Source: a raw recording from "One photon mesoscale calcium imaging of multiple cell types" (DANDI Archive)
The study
The collection images the dorsal cortex of mice expressing GCaMP6 in one neuron class (excitatory, or PV, SOM or VIP inhibitory interneurons), so that cortex-wide activity can be compared across cell types and between awake and anaesthetized states. Interneuron lines were imaged awake.

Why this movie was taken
It is one recording of many, not chosen for what it shows. Mouse SOM10 is awake, with GCaMP6 in somatostatin interneurons; no stimulus or behaviour is recorded. Both hemispheres are seen from above, front at the top. Left: 470 nm fluorescence, vessels dark. Right: 470 nm dF/F minus 395 nm dF/F (reference for blood-volume signals), relative to each pixel's median in this clip; brighter is more calcium, -8.4% (black) to +16.0% (white), so zero is dark grey. Signals are pooled; single cells are not resolved. The clip is a 59.7 s excerpt (raw frames 727-1326 of 2089), 200 frames, each averaging three 10 Hz frames (0.3 s per frame). Smoothed, shrunk, rotated and possibly mirrored; no motion or bleaching correction. Vessel-shaped changes and flicker outside the brain are residual blood or movement signals. Scale not reliably recorded.

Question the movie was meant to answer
How does pooled SOM interneuron calcium vary over time and across the dorsal cortex of an awake mouse, and how do the two hemispheres compare?

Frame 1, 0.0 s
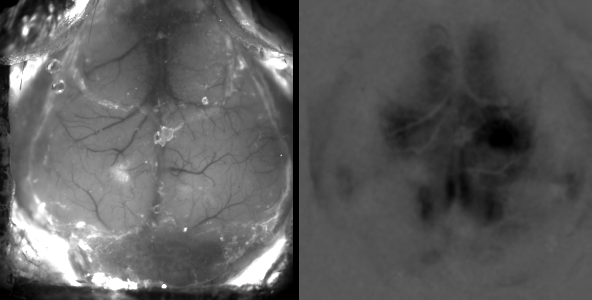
The somatostatin (SOM) interneurons of the dorsal cortex are in a relative lull at medial sites in both hemispheres. SOM cells are GABAergic. In other work, many are Martinotti cells: facilitating input from nearby pyramidal cells recruits them, and their axons rise to layer 1 and inhibit distal dendrites, restraining the excitation that drove them. VIP interneurons can inhibit them, and arousal and movement change their firing. GCaMP6 reports their calcium here as a pooled signal from cell bodies, dendrites and axons, in shares that one-photon imaging often leaves unknown (PMC7647397). With no stimulus or behaviour recorded, the experiment tests how this inhibitory population fluctuates spontaneously and whether the hemispheres, which are linked by callosal and shared subcortical inputs, vary together.

Calcium is lowest in a compact central patch, probably sensorimotor cortex, in the hemisphere shown at right, where it falls past the -8.4% display floor; its counterpart dips to about -5%, so the pattern is bilateral but unequal. Paired frontal areas, strips flanking the posterior midline (probably retrosplenial) and posteromedial patches are also below their medians, as are small far-lateral sites more weakly, while most other lateral cortex sits near its own. These lows mean less calcium than is typical for this clip, not silence. The veins look pale only because their signal dips less than the tissue around them, so they are not separate evidence of a blood-volume change, though haemodynamics may still contribute.

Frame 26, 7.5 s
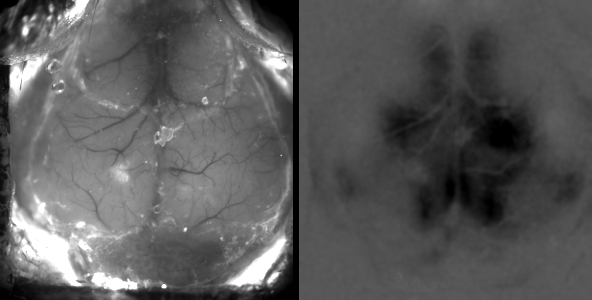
SOM interneurons in anterolateral frontal cortex were recruited in two brief bouts while the medial lull persisted. Calcium rose beside the low frontal strips in both hemispheres from 1.8 s to a peak near 3.0 s, had largely subsided by 3.6 s, then peaked higher at 4.8 s, at roughly 5% in the strongest spots. The second bout also reached bands farther back along the lateral cortex, probably orofacial or whisker somatosensory areas. By 5.7–6.0 s most of the rise had gone, followed at 6.3 s by a weak lateral patch in the hemisphere shown at right.

The near-simultaneous, roughly mirror-image rises fit callosal or shared subcortical drive, with local pyramidal cells probably exciting SOM cells that then feed back inhibition. A small face or mouth movement could be the trigger, but behaviour was not recorded, and the skull and vessels stayed motionless throughout, so a larger body movement is unlikely. That stillness, with the breadth of the rises and their indifference to vessels, makes calcium a better explanation than movement artefact or blood signal.

Medial areas stayed low, including the deeper central dip in the hemisphere at right, so these bouts were regional rather than a cortex-wide change of state.

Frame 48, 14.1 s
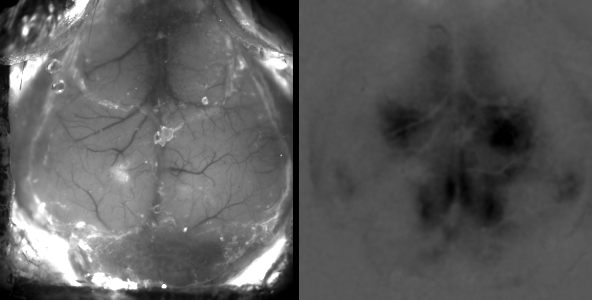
The SOM population stayed in its medial lull, but the lull's depth rose and fell by about 1% over a few seconds. It eased across the paired frontal, retrosplenial and posteromedial sites by 9.0–9.6 s, deepened by 10.8 s, then partly eased again by 14.1 s, most clearly in frontal cortex. Because separate sites in both hemispheres changed together while keeping the same map, a shared influence is likelier than independent local events. Candidates are fluctuating arousal, acting through neuromodulators or VIP inhibition, or varying excitation from pyramidal cells. The head stayed still, so movement did not drive these swings. The veins looked paler when the lull deepened only because their signal followed the tissue at smaller amplitude, so they say little about blood volume.

Lateral SOM cells were recruited only weakly: a rise near 12.6 s was strongest in lateral cortex of the hemisphere shown at right, a second near 13.5 s was anterolateral on both sides, and both had gone by 14.1 s. The central patch in the right hemisphere remained lowest throughout, largely beyond the display floor, so the hemispheres differ in depth, while how closely their central patches share timing is partly hidden.

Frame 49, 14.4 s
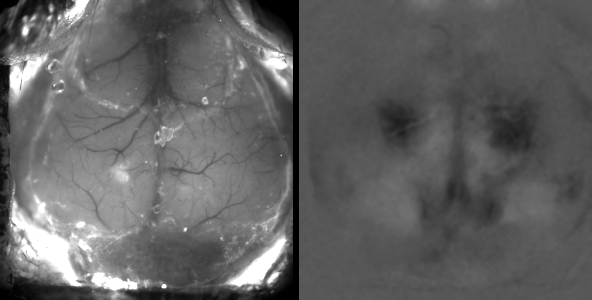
SOM interneurons are being recruited abruptly in both hemispheres, breaking the medial lull within one 0.3 s step. Calcium has risen slightly above the median in paired strips beside the midline, probably medial sensorimotor to parietal cortex, and in posterolateral patches that are probably visual cortex. The low frontal strips have largely returned to their medians. The central, retrosplenial and posteromedial sites have risen by about 2–4% too but remain low, so the new input adds to the earlier map without erasing it.

This is broader than the anterolateral bouts. In the same step the skull and vessels, motionless until now, begin to jitter very slightly, so the mouse has probably started to move, and movement with rising arousal becomes the leading explanation for the shared onset: it could excite pyramidal cells, which then recruit SOM cells. The jitter is far too small to create such broad, paired rises optically, and blood-volume changes usually develop more slowly, so calcium is the likelier main source. The deeper right dip rose more than its counterpart, leaving the two central patches nearly equal (about -4% each) and suggesting that their asymmetry depends on state.

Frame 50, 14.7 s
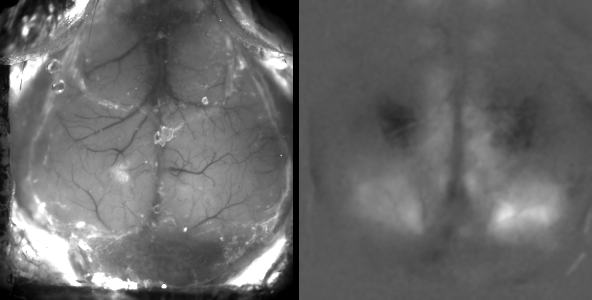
SOM recruitment is now strongest in posterolateral cortex, probably visual cortex, where calcium climbs steeply in both hemispheres within 0.3 s. The patch in the hemisphere shown at right rises more, with an intense focus at its medial edge; the opposite patch also peaks medially. The rise spills into the formerly low posteromedial sites, and the paired midline strips strengthen from retrosplenial towards medial frontal cortex.

This strengthens the case for a shared drive with regional weighting. Arousal or movement could excite visual and midline pyramidal cells, which then recruit SOM cells; an eye movement or changed visual input is also possible. New streaks at the lateral-posterior margin hint at slight movement, but motion alone would not readily explain such broad, paired rises.

The central sensorimotor patches remain below their medians, so recruitment is still selective. The dip at right has eased further and is now the shallower one, reversing the earlier asymmetry.

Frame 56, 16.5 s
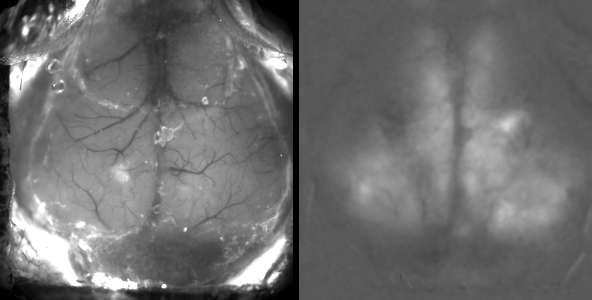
SOM recruitment is shifting from a visual-led phase to a medial and sensorimotor phase. Calcium in probable visual cortex peaked at 15.0 s in the hemisphere shown at right, then fell over about a second, consistent with a brief burst followed by calcium clearance and GCaMP6 decay. The central sensorimotor patches dipped slightly further at that peak, then recovered as the visual signal faded.

From 15.9 s the midline strips strengthened and extended into medial frontal cortex in both hemispheres. By 16.5 s a compact focus had risen sharply inside the former central low at right, while its counterpart had only returned near its median. The opposite posterolateral patch rose again, now strongest laterally, perhaps in higher visual cortex.

A single uniform pulse therefore no longer suffices: drive probably arrived in stages. A limb or body movement with rising arousal could excite sensorimotor pyramidal cells, which then recruit SOM feedback inhibition, but behaviour is unrecorded. The unilateral focus suggests local input added to a bilateral one.

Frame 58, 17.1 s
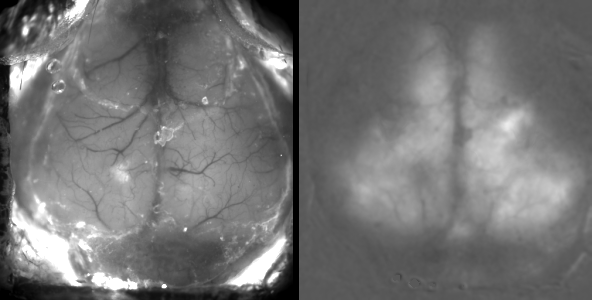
SOM recruitment is merging from separate patches into a nearly continuous medial and posterior territory in both hemispheres. Over 0.6 s, calcium rises steadily between the midline strips and probable visual cortex, lifting mean cortical signal from about 3.6 to 5.1%, and the medial frontal strips broaden. The central sensorimotor site opposite the focus, only near its median before, is now clearly above it. The focus itself persists and elongates, so the hemispheres are converging in extent but not in amplitude.

Filling in across areas suggests that a broad drive, probably rising arousal or movement, now dominates over local inputs. Wider pyramidal activity would recruit more SOM cells, spreading dendritic inhibition. Lingering calcium and slow GCaMP6 decay could also make staggered inputs overlap.

Anterolateral cortex, active in the early bouts at 4–5%, rises only about 2%, so this is a different network pattern, not uniform activation. The slight jitter of the skull and vessels has grown since 14.4 s, which fits a moving animal but is too small to explain this regional rise.

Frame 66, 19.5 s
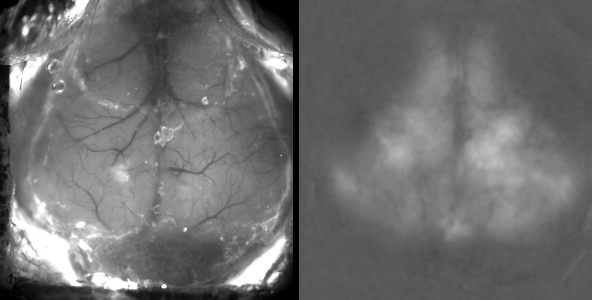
SOM recruitment is contracting from the merged territory into paired sensorimotor and far-lateral sites. In the hemisphere shown at right, the sensorimotor focus surged past the 16% display ceiling at 17.4–18.0 s as its strongest point moved posteromedially, perhaps across neighbouring limb or trunk representations. A smaller focus of about 10–12% appeared in the opposite hemisphere by 17.4 s, some 0.9 s after the right one, and remained through 19.2 s; both brightened again briefly at 18.9 s, so activity became more bilateral while still unequal. Later callosal input or a staged movement could explain the lag, with pyramidal cells recruiting local SOM feedback.

Probable visual cortex faded meanwhile, the medial frontal strips faded after a left-sided peak at 18.3 s, and compact posterolateral patches remained on both sides, perhaps higher visual or auditory cortex. The right focus took over a second to decline, consistent with falling drive plus calcium clearance and GCaMP6 decay, though some continued firing is likely. The broad drive proposed at 17.1 s therefore did not stay dominant; regional inputs again shape the map. Calcium remains raised, so the earlier medial lull has not returned.

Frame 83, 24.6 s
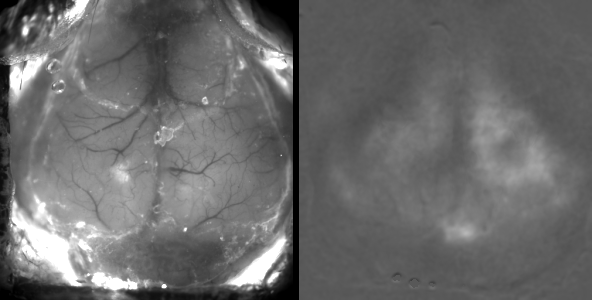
SOM interneurons fire a second, more synchronous sensorimotor bout, then disengage unevenly. The decline at 19.5 s was a pause: calcium climbs in both sensorimotor territories by 20.1–20.4 s, slackens at 21.0 s and surges again at 21.3–21.9 s as large, sharply bounded, nearly mirror-image patches, about 13% at right and 8% at left, with paired posterolateral sites rising too. That bilateral match suggests shared drive, perhaps two phases of limb or body movement, with pyramidal cells recruiting SOM feedback.

The patches then break up differently. At left, activity narrows to a posterolateral strip while medial frontal cortex strengthens at 21.9–22.8 s, perhaps a later motor or premotor stage. At right, an anterior band stands out at 22.5–23.4 s and a low centre opens. Recruitment meanwhile shifts backward: posterior cortex, probably visual, rises again to about 3–5% around 22.8–23.7 s, and the posterolateral rim at right strengthens to nearly 7% by 24.0 s. By 24.6 s the ring is uneven, fading anteriorly and strongest posterolaterally. Its centre may be losing drive first, be inhibited by VIP cells, or be dimmed by delayed, incompletely corrected blood volume.

By 24.6 s most cortex is fading towards its median, with the left lower. The bright posterior midline spot lies near the venous sinuses, so it may be residual blood signal.

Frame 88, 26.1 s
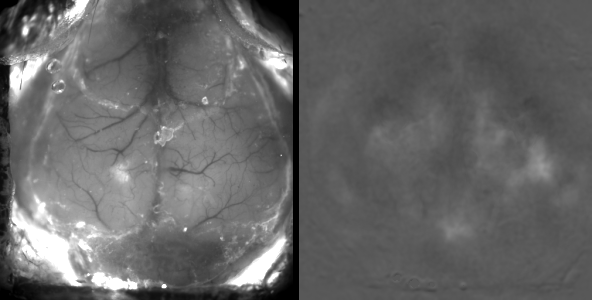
SOM interneurons across the sensorimotor territories are disengaging, but a lateral population in the hemisphere shown at right stays recruited. The medial and anterior parts of the ring fade steadily over 1.5 s, while its posterolateral edge holds most of its signal and stands out by 25.8 s as a compact focus, probably in whisker somatosensory (barrel) cortex. Calcium clearance and GCaMP6 decay could explain the gradual fading, but the focus outlasting its neighbours suggests continuing local drive, perhaps whisking or touch exciting pyramidal cells that recruit SOM feedback. Slower local decay remains possible.

The opposite sensorimotor patch weakens without an equally strong focus, so shared drive has given way to local, unequal activity. Frontal and anterolateral areas slip slightly below their medians on both sides, suggesting withdrawal of the broader input.

The posterior midline spot nearly vanishes by 25.8 s, then returns within 0.3 s; this weakens my slow blood-volume explanation, leaving sinus movement or calcium in retrosplenial cortex or underlying colliculus as alternatives.

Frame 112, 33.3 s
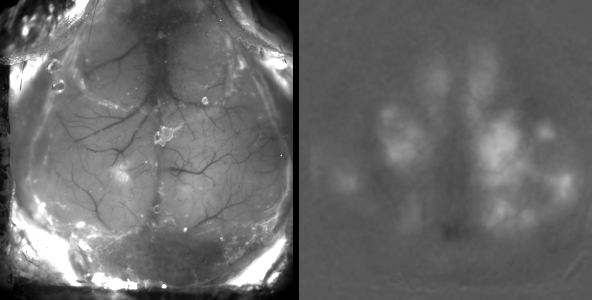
SOM interneurons hold a weak, mainly lateral pattern for about six seconds, then are recruited together across sensorimotor and medial frontal cortex in both hemispheres. The probable barrel focus at right stays near 4% until 30.6 s and is still visible at 32.4 s, long after the earlier bout, so renewed local drive, perhaps whisking, explains it better than slow GCaMP6 decay. From 30.6–30.9 s small foci appear in lateral cortex at left and in frontal and probable visual cortex at right; the lateral and visual ones peak near 31.5 s and most have faded by 32.4 s. The skull and vessels keep jittering slightly through this quiet stretch, so movement alone does not recruit the medial network.

From 32.7 s, large paired sensorimotor patches, medial frontal strips and far-lateral sites rise, the right sensorimotor patch reaching nearly 9% by 33.0 s; visual recruitment is mainly at right. This again fits shared drive, perhaps movement or arousal, exciting pyramidal cells that recruit SOM feedback. The former barrel focus is now only slightly above its median between active neighbours, so its inputs differ from theirs; VIP inhibition is possible.

The posterior midline spot turns dark as cortex activates, making a sinus-related blood or movement signal likelier than retrosplenial calcium.

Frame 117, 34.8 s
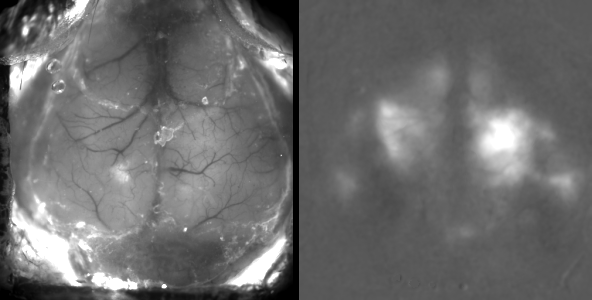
SOM interneurons in the sensorimotor cortex partly disengage, then are recruited again more strongly, while visual cortex drops out. Calcium in both sensorimotor patches slackens until 33.9–34.2 s, then climbs steeply over the next 0.6 s. In the hemisphere shown at right it becomes an intense, compact centre; at left it is weaker and concentrated along the lateral edge of the patch. The far-lateral sites also fade and recover, which suggests a second volley of shared drive rather than slow growth of the first. Sequential limb or body movements could supply it through pyramidal cells, with SOM cells returning dendritic inhibition.

Medial frontal cortex at left peaks around 33.9 s, before the sensorimotor surge, perhaps a premotor stage. Probable visual cortex at right fades by 34.5 s, so the drive is selective rather than a general arousal increase.

The posterior midline spot is now faintly bright despite stronger cortical activation, so its darkening at 33.3 s was not a consistent companion of activity.

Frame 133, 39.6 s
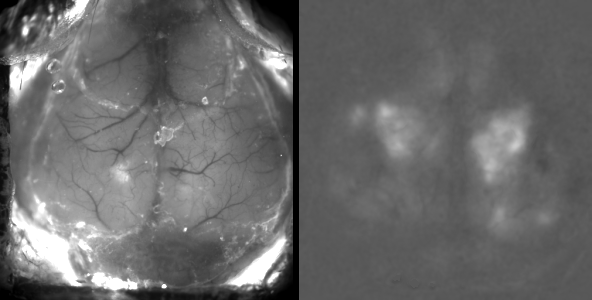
SOM interneurons hold a strong sensorimotor bout for over two seconds, then scale back to a weaker, more even bilateral pattern. In the hemisphere shown at right the intense centre stays at the display ceiling through 37.2 s, too long for GCaMP6 decay after one brief volley, so continued drive, perhaps ongoing movement, is likely. By 37.8 s it has collapsed to a plateau near 9%. At left, a compact anterolateral focus is strong at 37.2 s, dips, and is strong again at 38.7–39.0 s, reaching nearly 16%, while the right side stays at its plateau, so local input can re-recruit one hemisphere on its own.

Medial frontal cortex at left peaks at 36.6 s, then it and the far-lateral sites largely fade by 39.6 s, consistent with withdrawal of the wider drive. Posterior cortex rises weakly and briefly twice, at 36.6 and 38.1 s, more at right (4–5% posteromedially), with a lateral focus at left joining the second; two small foci, probably visual, are raised at right at 39.6 s. Shared drive therefore still arrives in short pulses on top of the sensorimotor plateau.

The former peak at right is now a small, dimmer hollow inside a brighter rim, echoing 24.6 s. Strongly driven sites may lose input or adapt first, or delayed blood volume may dim them.

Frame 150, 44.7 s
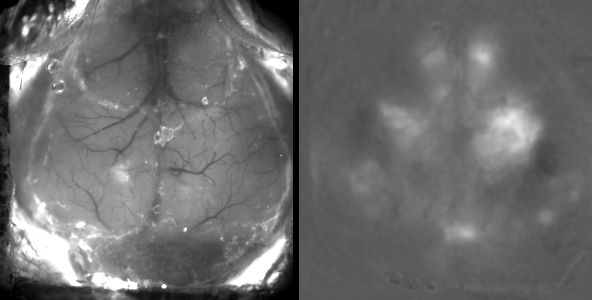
SOM interneurons in the sensorimotor cortex keep firing but become unequal again, and medial frontal cortex joins them. In the hemisphere shown at right, the patch stays raised for all five seconds, apart from a brief bilateral dip at 40.8 s, and strengthens anterolaterally by 44.7 s. Its hollow comes and goes: nearly filled at 40.2 s, clearest at 42.3–42.9 s, then shallower, so any loss of drive, adaptation or blood-volume dimming there was reversible. At left, the patch weakens to a narrow anterolateral band.

Medial frontal sites rise on both sides by 41.4 s. The right one grows to a compact focus of about 10% at 42.3–42.6 s, dips modestly and returns by 44.7 s; the left nearly fades at 43.2–43.5 s, then recovers. Here they follow sensorimotor recruitment, so my premotor-stage idea does not generalise; fluctuating arousal or sustained movement could drive both through pyramidal cells. A far-lateral patch at left is recruited briefly around 42.6 s.

Lateral cortex beside the sensorimotor patches, probably including barrel cortex, slips below its median, at left from 41.7 s and at right from about 42.3 s, darkest at right. VIP inhibition, reduced excitation or residual blood volume could explain this. The posterior midline spot flickers between about +6 and -2% from one 0.3 s step to the next until it stays bright from 44.1 s. Such reversals, absent while the head was still before 14.4 s, favour movement of the venous sinus over calcium.

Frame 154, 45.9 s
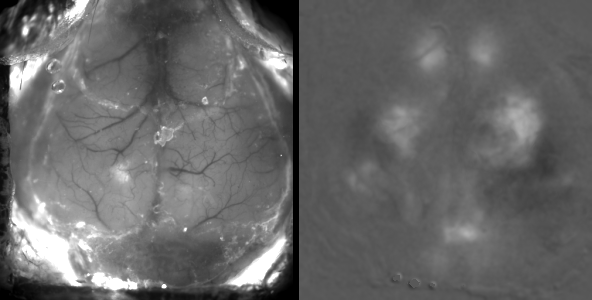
SOM recruitment is rebalancing between the hemispheres: sensorimotor and medial frontal activity falls in the hemisphere shown at right, while at left medial frontal cortex strengthens and the sensorimotor patch dips and partly recovers. At right, the medial half of the sensorimotor patch fades steadily from about 9 to 3% over 1.2 s and leaves an anterolateral crescent, consistent with local drive ending while calcium clears and GCaMP6 decays. At left, the narrow band dims at 45.0 s, then broadens by 45.3 s and extends slightly posteriorly by 45.9 s without regaining its strength at 44.7 s; that partial rise still needs fresh input, perhaps from movement of the other limb or delayed callosal excitation of pyramidal cells.

The medial frontal sites become nearly equal, near 5%, mainly because the right one falls, so the hemispheres even out partly through loss rather than transfer of activity. Slight movement outlines a left frontal vessel, but the broad frontal rise does not follow it.

Cortex posterolateral to the right patch stays below its median and the low area spreads posteromedially, so reduced excitation, VIP inhibition or residual blood volume remain possible. The posterior midline spot persists throughout, unlike its earlier flashes.

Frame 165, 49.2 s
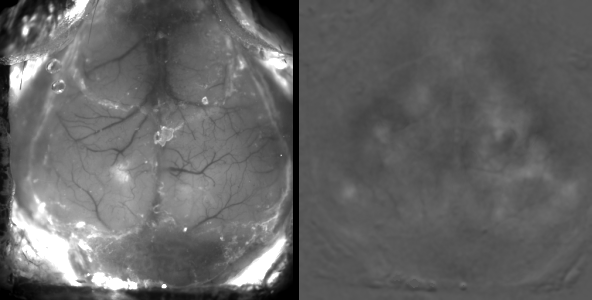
SOM interneurons in the sensorimotor and medial frontal cortex disengage in both hemispheres, ending the long bout, but not smoothly. Medial frontal calcium drops first, mostly by 46.8 s, while the right sensorimotor centre sinks below its median and opens a wide hollow. Both sensorimotor patches then rebound together at 47.4 s, a last bilateral volley that needs shared drive, before the left one largely collapses by 48.6 s. That drop of about a second fits ending drive followed by calcium clearance and GCaMP6 decay. The right crescent fades more gradually, so frontal and sensorimotor circuits, which had been balanced across the hemispheres at 45.9 s, do not shut down together.

The right hollow partly refills with the rebound, then shrinks to a compact pit that outlasts the surrounding activity. Decay alone would not readily leave it below its median, so local inhibition, adaptation or delayed blood volume remains possible.

The low cortex posterolateral to the right patch is deepest at 46.8–47.1 s, about -3%, and recovers as the sensorimotor bout ends. By 49.2 s a weak strip there and small far-lateral foci on both sides stand out, perhaps in whisker or higher sensory areas. This resembles the lateral pattern after the second bout and suggests a shift in drive, possibly as competing inhibition is released.

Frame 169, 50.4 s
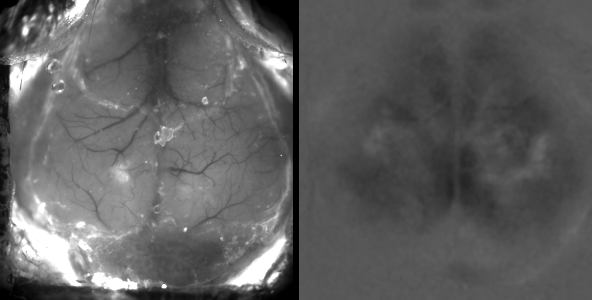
SOM interneurons are slipping back towards the medial lull that opened the clip, after a brief local rebound in the sensorimotor cortex shown at right. By 49.8 s the weak posterolateral strip there has strengthened and joined a C-shaped rim around the low pit. This needs renewed local drive, perhaps a small movement exciting pyramidal cells. The rim fades by 50.4 s as the pit loses contrast; a weak patch remains at left.

Frontal and lateral areas darken progressively from 49.5–49.8 s. Between 50.1 and 50.4 s, calcium then drops sharply, by 2–3%, in paired strips flanking the posterior midline, probably retrosplenial cortex, and more weakly across posterior cortex. The slight jitter of the skull and vessels, present since 14.4 s, subsides at the same step after a last twitch around 49.8 s, so the mouse has probably stopped moving. The symmetry and timing suggest withdrawal of a shared movement- or arousal-related excitatory drive, or VIP inhibition; the speed favours a neural contribution over blood volume.

The far-lateral foci have faded, so the lateral shift I proposed at 49.2 s was not sustained. Unlike the opening lull, the sensorimotor centres are not the lowest sites.

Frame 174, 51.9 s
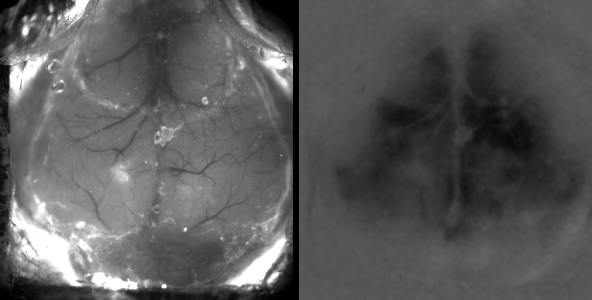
SOM interneurons are now disengaging across most of the dorsal cortex, and the lull deepens into a map much like the opening one. The C-shaped rim at right is gone by 50.7 s. From 51.0 s, calcium sinks steadily in both hemispheres through medial frontal, sensorimotor and posterolateral cortex. The retrosplenial strips were already low, so withdrawal started there and spread or was followed by the rest. Small foci in the right sensorimotor and far-lateral cortex resist until about 51.3 s, then fade, probably as the last local drive ends.

By 51.9 s the right sensorimotor patch is the lowest site, near -7%, and its counterpart is weaker, near -5%, so the difference from the opening lull that I noted at 50.4 s was transient. The skull and vessels are again nearly motionless, as they were in the opening lull, which supports a recurring quiet state of stillness and perhaps low arousal that withdraws pyramidal drive. The lull now reaches farther laterally, however. The pale veins are sinking with the tissue, only less deeply, so they do not show that blood volume exaggerates the fall, though a delayed blood signal after the long bout cannot be excluded.

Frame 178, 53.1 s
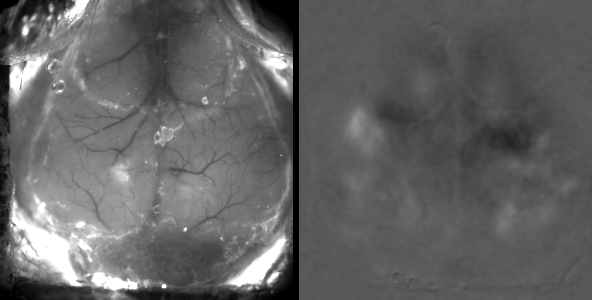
SOM interneurons are leaving the lull, and recruitment returns in lateral and posterior cortex first. The lull holds to 52.2 s, then lifts over less than a second through frontal, retrosplenial and posterior cortex in both hemispheres. The skull and vessels begin to jitter again at 52.8–53.1 s, so the exit, like the one at 14.4 s, accompanies renewed movement, which fits a returning shared drive such as rising arousal. By 53.1 s a compact focus has risen by about 5% within 0.3 s at left, just lateral to the sensorimotor low, probably in whisker or orofacial cortex. At right, weaker sites appear posteriorly, probably in visual cortex, and along the lateral side of the low. Whisking or a face movement could excite pyramidal cells there, which then recruit SOM feedback.

Both sensorimotor centres ease but stay below their medians, so exit from the lull is again selective, here led laterally rather than by the midline and visual sites of 14.4 s. Similar slight movement can therefore accompany different SOM maps, perhaps because different body parts are engaged.

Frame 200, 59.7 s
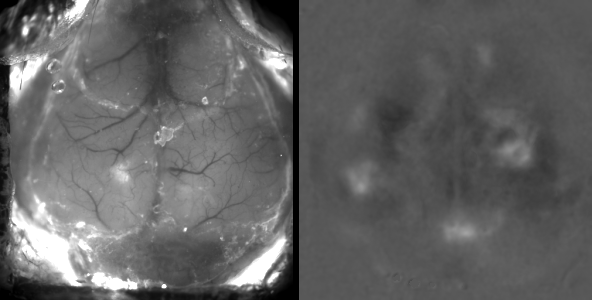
SOM interneurons leave the lull piecemeal, with different local populations recruited in each hemisphere. At left, two lateral foci peak in turn, the anterior at 53.7 s and the posterior at 54.6 s, each at 7–8%, probably in orofacial and whisker or higher sensory cortex. Both fade by 57.6 s, return by 58.5 s, and only the posterior one stays strong at 59.7 s. That return needs renewed drive, perhaps repeated whisking or face movement exciting pyramidal cells. A far-lateral site at right is clear at 53.4–53.7 s and again, more weakly, around 56.4 s.

In the right sensorimotor cortex, activity shifts around the low pit, from posterolateral at 53.4–54.3 s to anterolateral at about 54.9 s, then, after a faint fuller ring near 57.0 s, anterior at 58.5 s and finally posterolateral again, perhaps as neighbouring body representations are engaged. The pit was present before this activity, so adaptation or delayed blood volume after strong firing explains it less well than local inhibition or weak input. The core of the left counterpart stays at or below its median and ends among the lowest sites, so the fixed asymmetry I proposed at 51.9 s applies at most to the lull.

Retrosplenial and posterior cortex dip from about 54.3 s, return close to their medians by 56.7–57.0 s, and most of this territory dips again by 58.2 s. The posterior midline spot jumps to about 3% at 58.5 s, darkens by 59.4 s and is bright again at 59.7 s, too erratic to follow cortical calcium and probably linked to movement.

